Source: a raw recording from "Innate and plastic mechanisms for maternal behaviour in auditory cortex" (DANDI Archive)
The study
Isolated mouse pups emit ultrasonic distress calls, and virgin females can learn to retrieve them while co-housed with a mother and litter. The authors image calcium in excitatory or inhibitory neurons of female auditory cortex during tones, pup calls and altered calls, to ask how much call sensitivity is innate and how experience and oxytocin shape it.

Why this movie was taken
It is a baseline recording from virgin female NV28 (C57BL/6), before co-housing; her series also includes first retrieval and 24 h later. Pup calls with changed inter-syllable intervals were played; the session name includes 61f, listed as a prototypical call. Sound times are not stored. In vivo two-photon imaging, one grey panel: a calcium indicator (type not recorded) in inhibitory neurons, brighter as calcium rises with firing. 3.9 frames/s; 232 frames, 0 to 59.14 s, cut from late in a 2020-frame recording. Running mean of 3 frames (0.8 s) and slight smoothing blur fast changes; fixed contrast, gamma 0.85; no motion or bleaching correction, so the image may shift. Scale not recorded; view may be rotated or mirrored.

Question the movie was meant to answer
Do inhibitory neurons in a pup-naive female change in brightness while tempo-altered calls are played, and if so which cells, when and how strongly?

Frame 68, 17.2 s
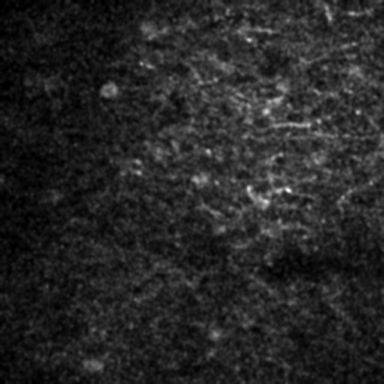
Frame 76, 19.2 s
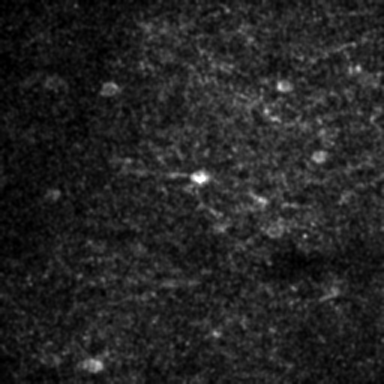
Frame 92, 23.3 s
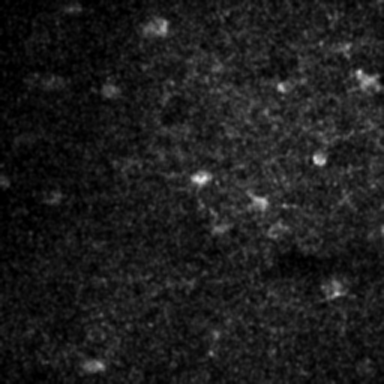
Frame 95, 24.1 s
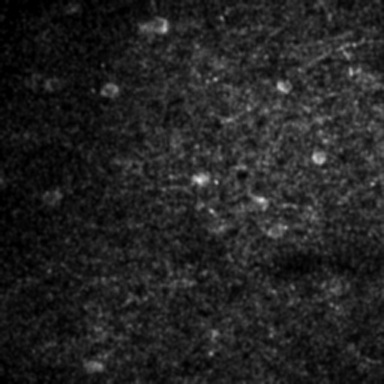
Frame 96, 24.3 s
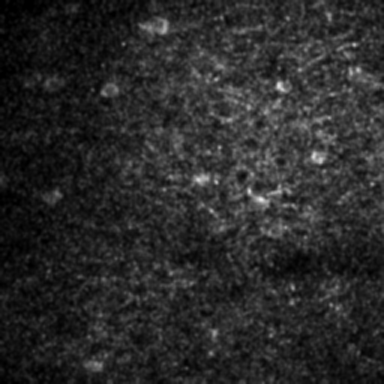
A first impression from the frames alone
Field-wide neuropil calcium surges that repeatedly light the same fibres with few visible somata joining. Frames: neuropil brightens in surges peaking near 17.4, 24.8, 29.7 and 41.2 s, with a smaller one at 42.5 s. The same horizontal fibres and the short curved process beneath the soma above the right-hand cell light up at 17.2, 29.4 and 41.0 s. The vessel stays dark and somata stay in view, which argues against a light leak or a laser change. The shifts near 44 s swapped cells without such a rise. Known: in striatal cholinergic interneurons, synchronous neuropil signals mostly reflect spikes spreading through many arbors (PMC6338468). Inference: unseen interneurons, or labelled axons arriving from elsewhere, are recruited together while most visible somata are not. All surges fall between about 17 and 43 s, so they may belong to one state period.

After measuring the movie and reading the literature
Inhibitory nerve fibres flare together in brief surges
In the hearing cortex of one mouse that had never cared for pups, a mesh of fine inhibitory-neuron fibres brightened together four times in a minute, three of the four lighting clearly the same fibres, while cell bodies in view joined no more often than chance.

The cause of these surges cannot be tested here: there is no sound log, pupil or running trace, or calcium-independent channel. What is seen is a real, repeated brightening of fine labelled processes in one field of one naive mouse.

Neuropil peaks at 17.4, 24.8, 29.7 and 41.2 s, at 1.43 to 1.68 times its median. The strongest evidence for biology is that the fine pattern returns. Because a uniform gain change could also make change maps alike, the median image was removed. Three surges (17.4, 29.7, 41.2 s) still match at 0.52-0.56, above every one of 511 control pairs; the largest, at 24.8 s, matches at 0.25-0.39, above the 95% level (0.13) but not the control maximum (0.40). So 3 of 4 clearly relight the same fibres.

Depth motion is the obvious alternative. Quiet frames with matching soma shapes lack the rise, and a leave-one-out fibre template is 1.8 to 3.7 times stronger at every surge than in any quiet frame. One matched frame of 16 was high, but it lies in the 42.5 s shoulder. The first surge has the weakest match.

Some measurements go against a purely fibre-bound signal. The vessel core brightens by 15-42%, and the darkest tissue rises about half as much as mid-brightness neuropil. Out-of-focus fluorescence is the likeliest reason; a small diffuse light component is not excluded. Visible somata do not join beyond chance: 3 of 48 events after neuropil subtraction. The upper-left soma's rise at every surge in raw brightness is therefore mostly shared background.

Sound remains a rival. A later movie of this mouse has surges locked to a 40-frame cycle, found after looking. If that cadence and phase apply here, 1 of 4 surges is on beat and 3 are off; folding shows no locking (p=0.48). The real schedule is unknown.

Field-wide rises of some size appear in 5 of 5 other movies, but repeated fibres in only 1 of 5, and not in the same mouse's other naive movie. Heavier averaging may hide them. The running mean can widen surges but cannot make the same fibres return seconds apart.

The best reading is synchronous calcium in inhibitory processes, many from cells out of plane, with a spontaneous or state-related cause favoured but untested; image motion gave it no support. The source paper could not be opened. The nearest opened result is field-wide neuropil bursting in striatal interneurons (PMC6338468). What is left is a fibre-resolved case in auditory cortex: a new case of a known kind.

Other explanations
1. SOUND-EVOKED, about 0.25-0.3 for most surges. True sound times cannot be tested. In rec_15980842 surges at 6.4, 26.6, 37.1 and 57.6 s sit at phase 4-5 of a 40-frame cycle (shuffle p=0.0002; period noticed first, then tested; two other large peaks at 10.0 and 40.2 s are off phase). rec_15980892 is weaker (p=0.035). Three other movies and the main movie show no significant locking (main p=0.48). If the same cadence and phase hold in the main movie, 1 of 4 surges (17.4 s) is on beat and 3 of 4 off; that schedule is assumed, not known.
2. DEPTH MOTION, about 0.05. Against: checks. Still open: the 17.4 s surge has the poorest shape match (0.78).
3. LASER, GAIN OR LIGHT LEAK, about 0.04. Against: uneven rise; fibre match after removing the median image. For: change maps correlate 0.24-0.37 with the median image, and dark tissue and vessel also rise. A small diffuse addition is not excluded; out-of-focus fluorescence is likelier.
4. LONG-RANGE AXONS, about 0.05: unexpected if only inhibitory cells are labelled; labelling method unread.
5. DELAYED SOMATIC RECRUITMENT: three of twelve somata best correlate 2.6-3.8 s later (p 0.04-0.05, uncorrected), not after 41.2 s. Weak.

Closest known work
Nearest: PMC6338468 (opened at passages). GCaMP6s in striatal cholinergic interneurons: recurring rapid neuropil bursts filling the field, starting about 2 s before somatic events. Same: field-wide bursts in interneuron neuropil. Differs: striatum, one cell type, one-photon endoscope, freely moving mice. Left as new: individual inhibitory fibres resolved in auditory cortex, 3 of 4 surges in one naive mouse relighting the same ones, without visible somata above chance.
PMC10963032 (opened at passages): chandelier cells in visual cortex highly correlated and arousal-driven; one subtype, visual cortex.
PMC10238096 (opened at passages): cholinergic and noradrenergic cortical axons share a behavioural-state signal; neuromodulatory axons, not interneurons.
PMC10216262 (opened at passages): somatostatin cells of auditory cortex and arousal; neuropil subtracted as contamination in the passages read.
PMC6428725 (abstract only): calcium in dendrites of hippocampal interneurons.

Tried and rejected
A check printed nothing (its saved registration was reused); figures come from later calls. The first vessel box missed the vessel and was replaced by a mask found from the data.
Image motion: no link. Regular timing: best period 47; none convincing after allowing for the number tried. Cadence locking absent in the main movie, rec_15980812, rec_15980889 and rec_15980598. Soma participation: chance, 3 of 48. Same-fibre test negative in 4 of 5 other movies.
Could processing have made it? The centred 3-frame mean widens events and blurs onset order below 0.8 s but cannot light the same fibres seconds apart. In whole-field mid-brightness neuropil 4, 4, 3 and 1 frames exceed 1.25 times median, so true durations are unresolved. The image is one plane, not a projection. The excerpt is 59 s of about 517 s, so a restriction to 17-43 s, or any 'state period', cannot be judged.

